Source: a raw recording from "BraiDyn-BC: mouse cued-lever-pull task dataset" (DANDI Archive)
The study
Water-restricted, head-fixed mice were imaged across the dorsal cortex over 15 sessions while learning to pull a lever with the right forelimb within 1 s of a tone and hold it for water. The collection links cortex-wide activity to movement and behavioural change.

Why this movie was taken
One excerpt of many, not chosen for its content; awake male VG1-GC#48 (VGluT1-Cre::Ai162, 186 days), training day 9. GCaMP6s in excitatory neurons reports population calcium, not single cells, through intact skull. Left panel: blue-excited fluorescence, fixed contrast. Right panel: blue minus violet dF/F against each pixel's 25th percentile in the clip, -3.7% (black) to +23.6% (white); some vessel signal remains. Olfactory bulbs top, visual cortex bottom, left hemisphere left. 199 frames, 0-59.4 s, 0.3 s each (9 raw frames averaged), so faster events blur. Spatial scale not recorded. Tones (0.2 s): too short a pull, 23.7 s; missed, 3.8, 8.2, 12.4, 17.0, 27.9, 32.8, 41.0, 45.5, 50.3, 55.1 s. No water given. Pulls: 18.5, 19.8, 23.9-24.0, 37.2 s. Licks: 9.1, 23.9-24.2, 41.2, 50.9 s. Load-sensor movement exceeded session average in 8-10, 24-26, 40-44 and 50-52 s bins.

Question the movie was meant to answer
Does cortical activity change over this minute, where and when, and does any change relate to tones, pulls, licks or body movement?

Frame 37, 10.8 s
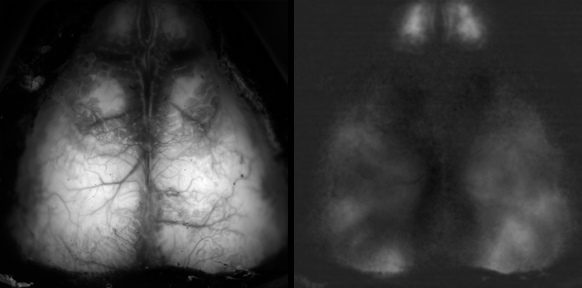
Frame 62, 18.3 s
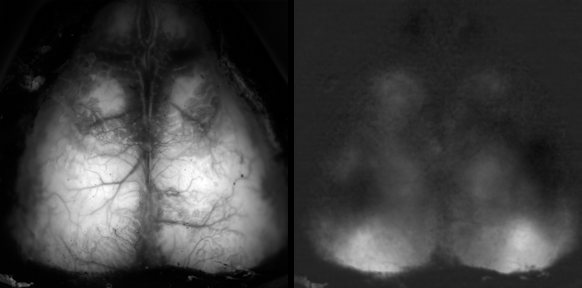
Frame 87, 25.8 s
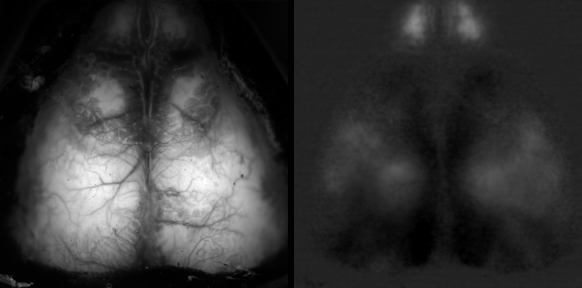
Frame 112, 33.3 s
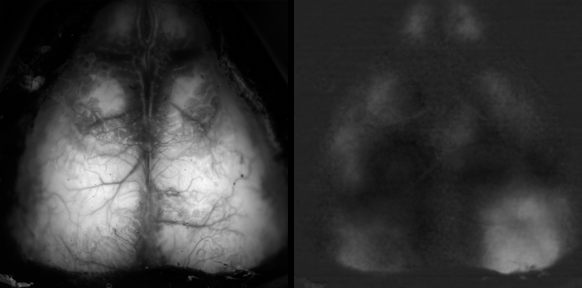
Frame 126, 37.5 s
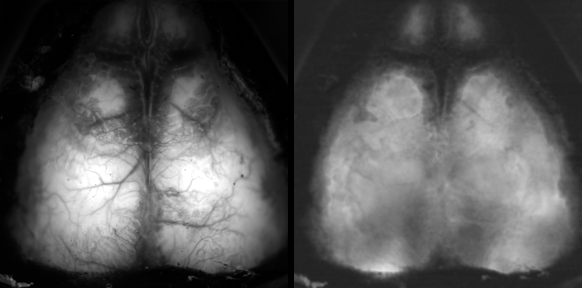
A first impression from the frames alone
Frontal motor cortex withdraws before somatosensory cortex after nearly every broad surge, sometimes dipping below baseline. Seen: frontal signal is lost while paired somatosensory patches stay raised in the declines sampled at 10.8, 25.2-25.8, 38.4, 43.2, 52.5-53.1 and, weakly, 57.6 s. At 38.4, 52.5 and 57.6 s frontolateral cortex is below its own baseline. Established: limb and body feedback reaches somatosensory cortex and can outlast motor commands. Inference: motor drive ends first or frontal cortex is actively suppressed at the end of a movement. Area-specific GCaMP clearance or a delayed blood-volume dip are rivals, although the 44.1 s rebound and the 45.6 s frontal event show that each territory can rise alone.

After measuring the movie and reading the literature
Frontal cortex quiets before body-sense cortex
When activity surges across both the frontal motor area and the body-sensing area of a mouse's cortex, the frontal area usually fades first, by a few tenths of a second to about two seconds; the dataset's own paper already describes a similar order after lever pulls, and why it happens is untested here.

What cannot be said comes first. The main movie has no limb video and only 2 s load bins, so nothing here times the end of a movement, and no silencing or calcium-independent control exists. Over all fifteen cortex-wide peaks the claimed order is not significant (9 for, 4 against, p=0.42).

In surges that raise both areas, however, the order is clear. By one fixed rule, set after I had seen the traces, the medial somatosensory patch falls to half its peak after frontal cortex in 7 of 7 surges, median 0.53 s, and in 43 of 46 over six movies and four mice, with none reversed. It holds in 7/7 and 41/46 in uncorrected blue fluorescence, with one reversal. A local baseline brings a few reversals in other movies. The main-movie result does not depend on threshold or baseline, movement or bleaching.

Processing still matters. Implied violet signal dips about 5-7% in the somatosensory patch and hardly in frontal cortex, so its subtraction stretches the tail; at 42 s the lag halves without it. Averaging to 0.3 s makes the shortest lags unsafe.

The first reader's further claims weaken. The dip below baseline is expected a quarter of the time and is no deeper than chance in this movie (p=0.14), though it is in rec_16130888, and in blue in rec_16131120. Retrosplenial cortex falls as early as frontal, and visual cortex is late like somatosensory cortex.

For the cause, the lever-hold movies are informative. In 13 of 13 pulls of at least 2 s, frontal signal first halved before the lever was released, so its fall is not tied to the end of the pull. But somatosensory signal outlasted release in only 6 of 13, frontal signal recovered in 3, and onset delays enter too. I therefore favour a brief onset-related frontal burst with a longer, later somatosensory response at about 60%, not a response held throughout the bout. Slow calcium clearance is a serious rival in the main movie: area-specific deconvolution leaves 0.19 s in 5 of 7 surges, and nothing in rec_16130825. It does not account for lags of 1.25-4.34 s in two mice. Feedback from limbs is an inference.

The source paper already states the contrast: secondary motor cortex quickly recovers after a lever pull while primary motor and somatosensory cortex stay raised. What is left is the size of the lag, its presence in unrewarded surges, and its survival without blood-flow correction. In spontaneous locomotion anterior M2 stays elevated after stopping, so no general rule follows.

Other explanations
1. Slower calcium clearance in somatosensory cortex: about 25% as the main cause in the main movie. For: slower fastest decay (tau 0.67 vs 0.35 s); area-specific deconvolution cuts the lag to 0.19 s, 5/7 surges, and over all 15 peaks to 0.10 s; removes it in rec_16130825. Against: lags of 1.25-4.34 s in 11 long pulls of two mice.
2. Delayed blood-volume dip being subtracted: contributes, about 10% as main cause. For: implied violet dips in the somatosensory patch. Against: order stays 7/7 in uncorrected blue, 41/46 over six movies. Violet was inferred from the two panels, not seen; no calcium-independent mouse was available.
3. Active frontal suppression at movement end: under 5%. For: dips exceed chance in rec_16130888 and, in blue, rec_16131120. Against: not in the main movie (p=0.14), blue somatosensory signal dips too in rec_16130888 (p=0.014), and frontal falls before lever release in 13/13 long pulls. Silencing or inhibitory-cell recordings would be needed.
4. General somatosensory delay (onset and offset): a likely partner. Rises are mixed in the main movie (-0.55 to 0.19 s; 3 vs 3 of 9) but mostly later in the others.
5. Motion, bleaching, repeated frames: excluded.

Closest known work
NEAREST: PMC12307678 (opened in passages). Same dataset and same contrast (MOs recovers quickly, somatosensory stays up). Differs: rewarded-pull average, one example session, other somatosensory subfields, no lags. What is left: lag sizes, the order in unrewarded surges, and its survival in blue fluorescence.
PMC10120783 (opened in passages): wide-field locomotion; S1 most active in steady walk, M1/M2 decreases after motorised stopping, but anterior M2 stays elevated after spontaneous stopping, against a general frontal-first rule.
PMC9671502 (opened in passages): wide-field lever pulls and limb movements, about pre-movement signals.
PMC9732016 (opened in passages): corticospinal photometry in lever press; M1 rather than S1 cells continue during movement, opposite in sign, different cells.
PMC8285666 (not opened, abstract excerpt): cortical suppression and sustained activity in delayed licking; a different task.

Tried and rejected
- Unselected peaks in the main movie: 9 vs 4 of 15, p=0.42.
- Whole-trace cross-correlation: peak at +0.3 s in main, but negative in rec_16131084 and weak in rec_16131120.
- Frontal dip vs circular shift: not significant in main; significant in rec_16130888 and, in blue, rec_16131120.
- Somatosensory 'tonic through the pull': only 6/13 outlast release; my earlier wording that it lasts through the bout is withdrawn.
- Time reversal as a check that longer traces do not trivially win: rises show no matching earlier somatosensory start, so width alone does not explain the order.
- Could processing make it? The 9-frame averaging (0.3 s) makes lags under about 0.3 s unsafe, including most deconvolved ones. Per-pixel baseline and threshold choice do not make it in the main movie (7/7 throughout). Violet subtraction enlarges it. A one-minute excerpt per session limits generality.
- Nine literature searches found no paper measuring this order in unrewarded surges.
- Could not be run: limb/face alignment, full-rate decay, separate violet movie, calcium-independent mouse, frontal silencing.

